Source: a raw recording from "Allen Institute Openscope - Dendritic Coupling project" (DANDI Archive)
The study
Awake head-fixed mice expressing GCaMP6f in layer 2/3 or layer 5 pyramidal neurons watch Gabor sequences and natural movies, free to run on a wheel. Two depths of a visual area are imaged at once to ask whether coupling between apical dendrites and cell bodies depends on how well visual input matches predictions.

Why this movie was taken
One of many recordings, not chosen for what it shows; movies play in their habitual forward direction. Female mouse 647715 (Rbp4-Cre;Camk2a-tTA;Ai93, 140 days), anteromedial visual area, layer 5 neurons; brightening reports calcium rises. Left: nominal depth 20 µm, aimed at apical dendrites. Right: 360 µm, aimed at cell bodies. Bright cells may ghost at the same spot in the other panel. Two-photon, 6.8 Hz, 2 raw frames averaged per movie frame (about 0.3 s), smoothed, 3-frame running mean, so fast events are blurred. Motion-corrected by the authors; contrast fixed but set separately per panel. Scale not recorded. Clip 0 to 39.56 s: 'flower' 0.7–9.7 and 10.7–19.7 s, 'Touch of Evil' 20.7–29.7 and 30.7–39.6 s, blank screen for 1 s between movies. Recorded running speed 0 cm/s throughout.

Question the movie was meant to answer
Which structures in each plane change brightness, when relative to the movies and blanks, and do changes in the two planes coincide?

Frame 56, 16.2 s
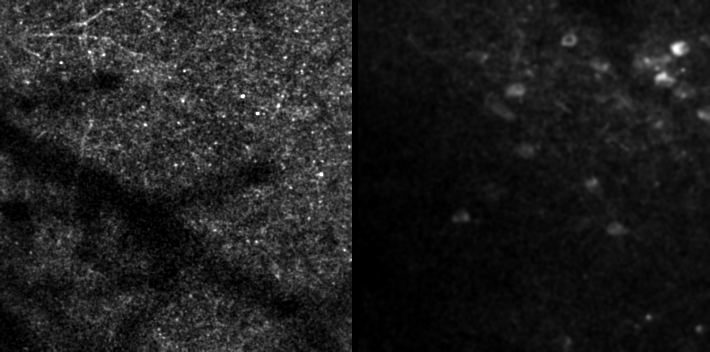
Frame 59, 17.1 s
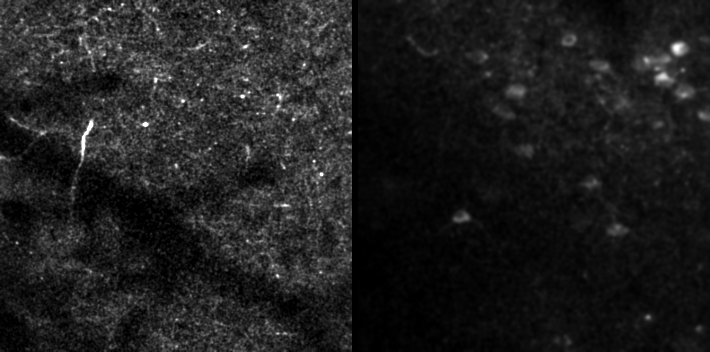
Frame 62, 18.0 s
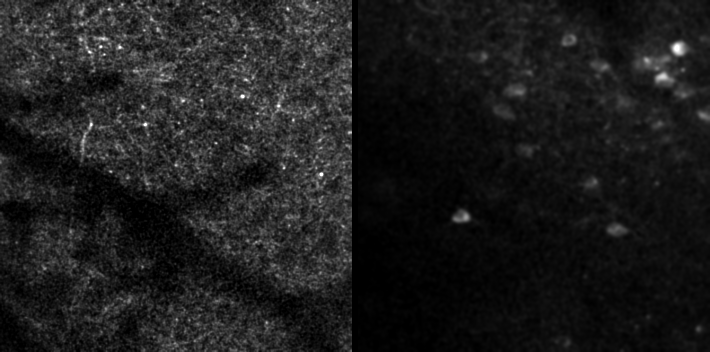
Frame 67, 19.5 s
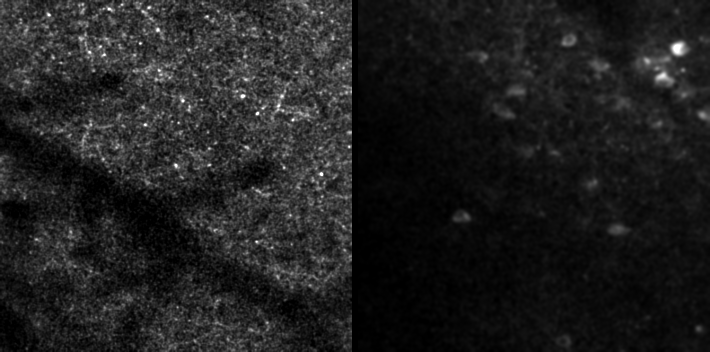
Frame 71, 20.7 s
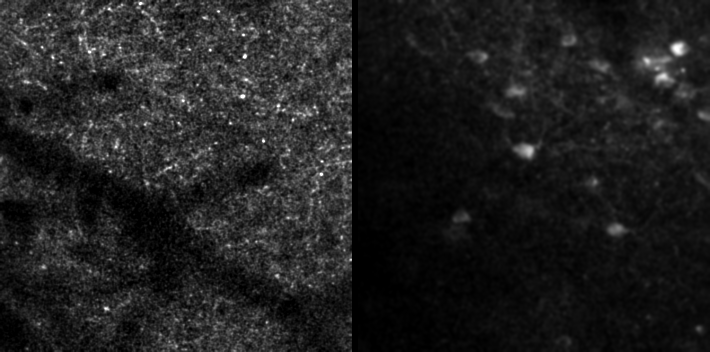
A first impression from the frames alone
The largest dendritic event accompanies a modest somatic rise, and the soma's largest burst leaves that dendrite quiet. Seen: at 16.8-17.1 s the process goes from faint to saturated and its continuation across the vessel lights up. The isolated soma, close to its lower end in projection, rises only moderately (17.1-18.0 s). At 24.5-24.8 s the same soma is brilliant with a long process lit, yet this layer 1 process stays at its resting level. Established: tuft calcium spikes and backpropagating spikes are distinct sources of dendritic calcium, and backpropagation can fail. Inference: if both belong to one cell, this is a double dissociation within one neuron, with strong tuft and weak soma, then weak tuft and strong soma. Untraced anatomy and probable focal movement near 17 s are the main caveats. It is the best single event here for the coupling question.

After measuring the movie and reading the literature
Flashing dendrite probably belongs to a different neuron
A surface dendrite and a deep cell body that looked like one neuron behaving oddly are probably two neurons: in two recordings of one mouse, 15 days apart, the dendrite flashed twice, both times with a faint deep glow elsewhere but only once with that cell body.

The deciding test, tracing the process to its cell body, cannot be run here. What follows rests on two process events in one mouse.

The reader saw real events. At 16.8-17.7 s a layer 1 process beside the vessel flashes from about 75 to at least 164 display units, with its continuation and side branches. The isolated layer 5 soma rises moderately then, and far more at 24.8 s when the process does nothing. Across the clip the process joins 1 of 4 soma events. Image shift and template correlation are steady, so calcium is likelier than refocusing. Frame averaging and the running mean blur timing, and saturation hides amplitude, but neither could create or erase these events. Projection of two planes is what makes the pairing doubtful.

A dissociation inside one neuron requires both structures to be one cell. I asked which deep place follows the process best over the whole clip. It was a faint glow near the left edge (r = 0.73; shifted controls never above 0.47), not the soma (r = 0.14, no better than controls). Removing field-wide brightness leaves the same place on top. The glow is not raised at the peak of the soma's burst, and the upper plane has no counterpart at its spot.

The same field 15 days later gives a second test. The process flashes once, the left-edge glow rises, and the soma stays at baseline while other somata give clear events. A map from shared somata places the first glow within about 4 pixels of the second. So the glow joins 2 of 2 process events, the soma 1 of 2. The other same-mouse movie was no test.

Evidence against my reading: near the main event the soma also correlates (0.74; glow 0.88), as do several other places. The glow rose once without the process in the repeat, when other somata fired, and slightly in the main movie during a field-wide rise. In the repeat it started climbing before the flash, and the top correlation moves about 16 pixels after field-wide brightness is removed. I therefore separate the claims: the soma is not the parent, about 85%; the glow is the parent, about 75%. What the glow is remains inferred.

Nearest known work, opened: PMC6974354. In reconstructed layer 5 neurons nearly all tuft events reach the soma, many somatic events fade, and other labelled neurons are a recognised cause of false local events. Nothing biological is new here; the lesson is that pairing by projected nearness can mislead and repeat sessions can expose it. No paper on this dandiset was found.

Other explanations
1. One neuron with the reader's double dissociation, about 4%. For: near-coincidence at 17 s; the process's lower end (about 73,200) is about 34 px from the soma. Against: the lower end is about 42 px from the glow, so nearness hardly discriminates; soma flat in the repeat; overall r 0.14.
2. One neuron with ordinary failure of somatic bursts to reach the tuft, about 6%. For: such attenuation is documented; 3 of 4 main-movie soma events lack the process. Against: the repeat would then need a tuft event with a silent soma, which that paper reports as rare.
3. Focal movement making the flash, about 3%. Against: stable shift and template correlation; the left plane otherwise shows little in the repeat. The animal was running in the repeat, and no per-frame axial position is available.
4. Parent is neither the soma nor the glow, about 12%. For: many left-panel spots and deep places also rise at f59-61 of the main movie; the glow has rises of its own. Against: in the repeat the left plane shows little beyond the process and one companion spot, yet the glow rises.
Chance (inference): four soma events in 40 s with a +/-0.5 s window give roughly 10% for this soma alone, more with about 15 somata to choose from.

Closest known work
PMC6974354 (opened, passages; Francioni et al. 2019, layer 5, V1, awake mouse). Same: soma and tuft calcium compared in layer 5 cells. It reports almost all tuft events visible in the soma, around 40% of somatic events attenuating before the tuft, and warns that contamination from other labelled neurons and movement can be mistaken for local dendritic activity. Different: sparse labelling with each neuron reconstructed; here labelling is denser and untraced, in AM. Left as new: only this example, a repeat session arguing against one nearness-based pairing; no new biology.
PMC10860604 (opened, passages): tracked somata and distal dendrites over days, not in the same neurons.
PMC10192216 (found, not opened): data descriptor of soma and apical dendrite recordings.
PMC11677229 (found, not opened): tuft-wide calcium spikes in layer 5 during learning.

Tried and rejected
Focal movement as the main cause: not supported. Glow as a ghost of the upper plane: rejected, no left-panel rise at its position. Stimulus locking: no process rise at the matching time of the first 'flower' showing, read from the whole-clip trace. Finding the soma's own tuft: apart from the ghost (r 0.89), left-panel correlations up to 0.62 lie within the shift null (0.47-0.78), so none could be assigned. rec_15984526: soma near (60,243) silent (z max 1.9), process not identifiable, predicted glow site silent; no test. Soma lag: main-movie r improves to 0.22 when the soma is taken 2 frames later, still below the glow (0.79 at 1 frame), and no lag helps in the repeat (0.02 or less). Order of onset cannot be read at 0.3 s with a running mean and saturation. A plain-disk trace gave the soma one rise at f7 of the repeat (z 5.3) that is absent from the six largest values of the ring-corrected trace; the process did not flash then.

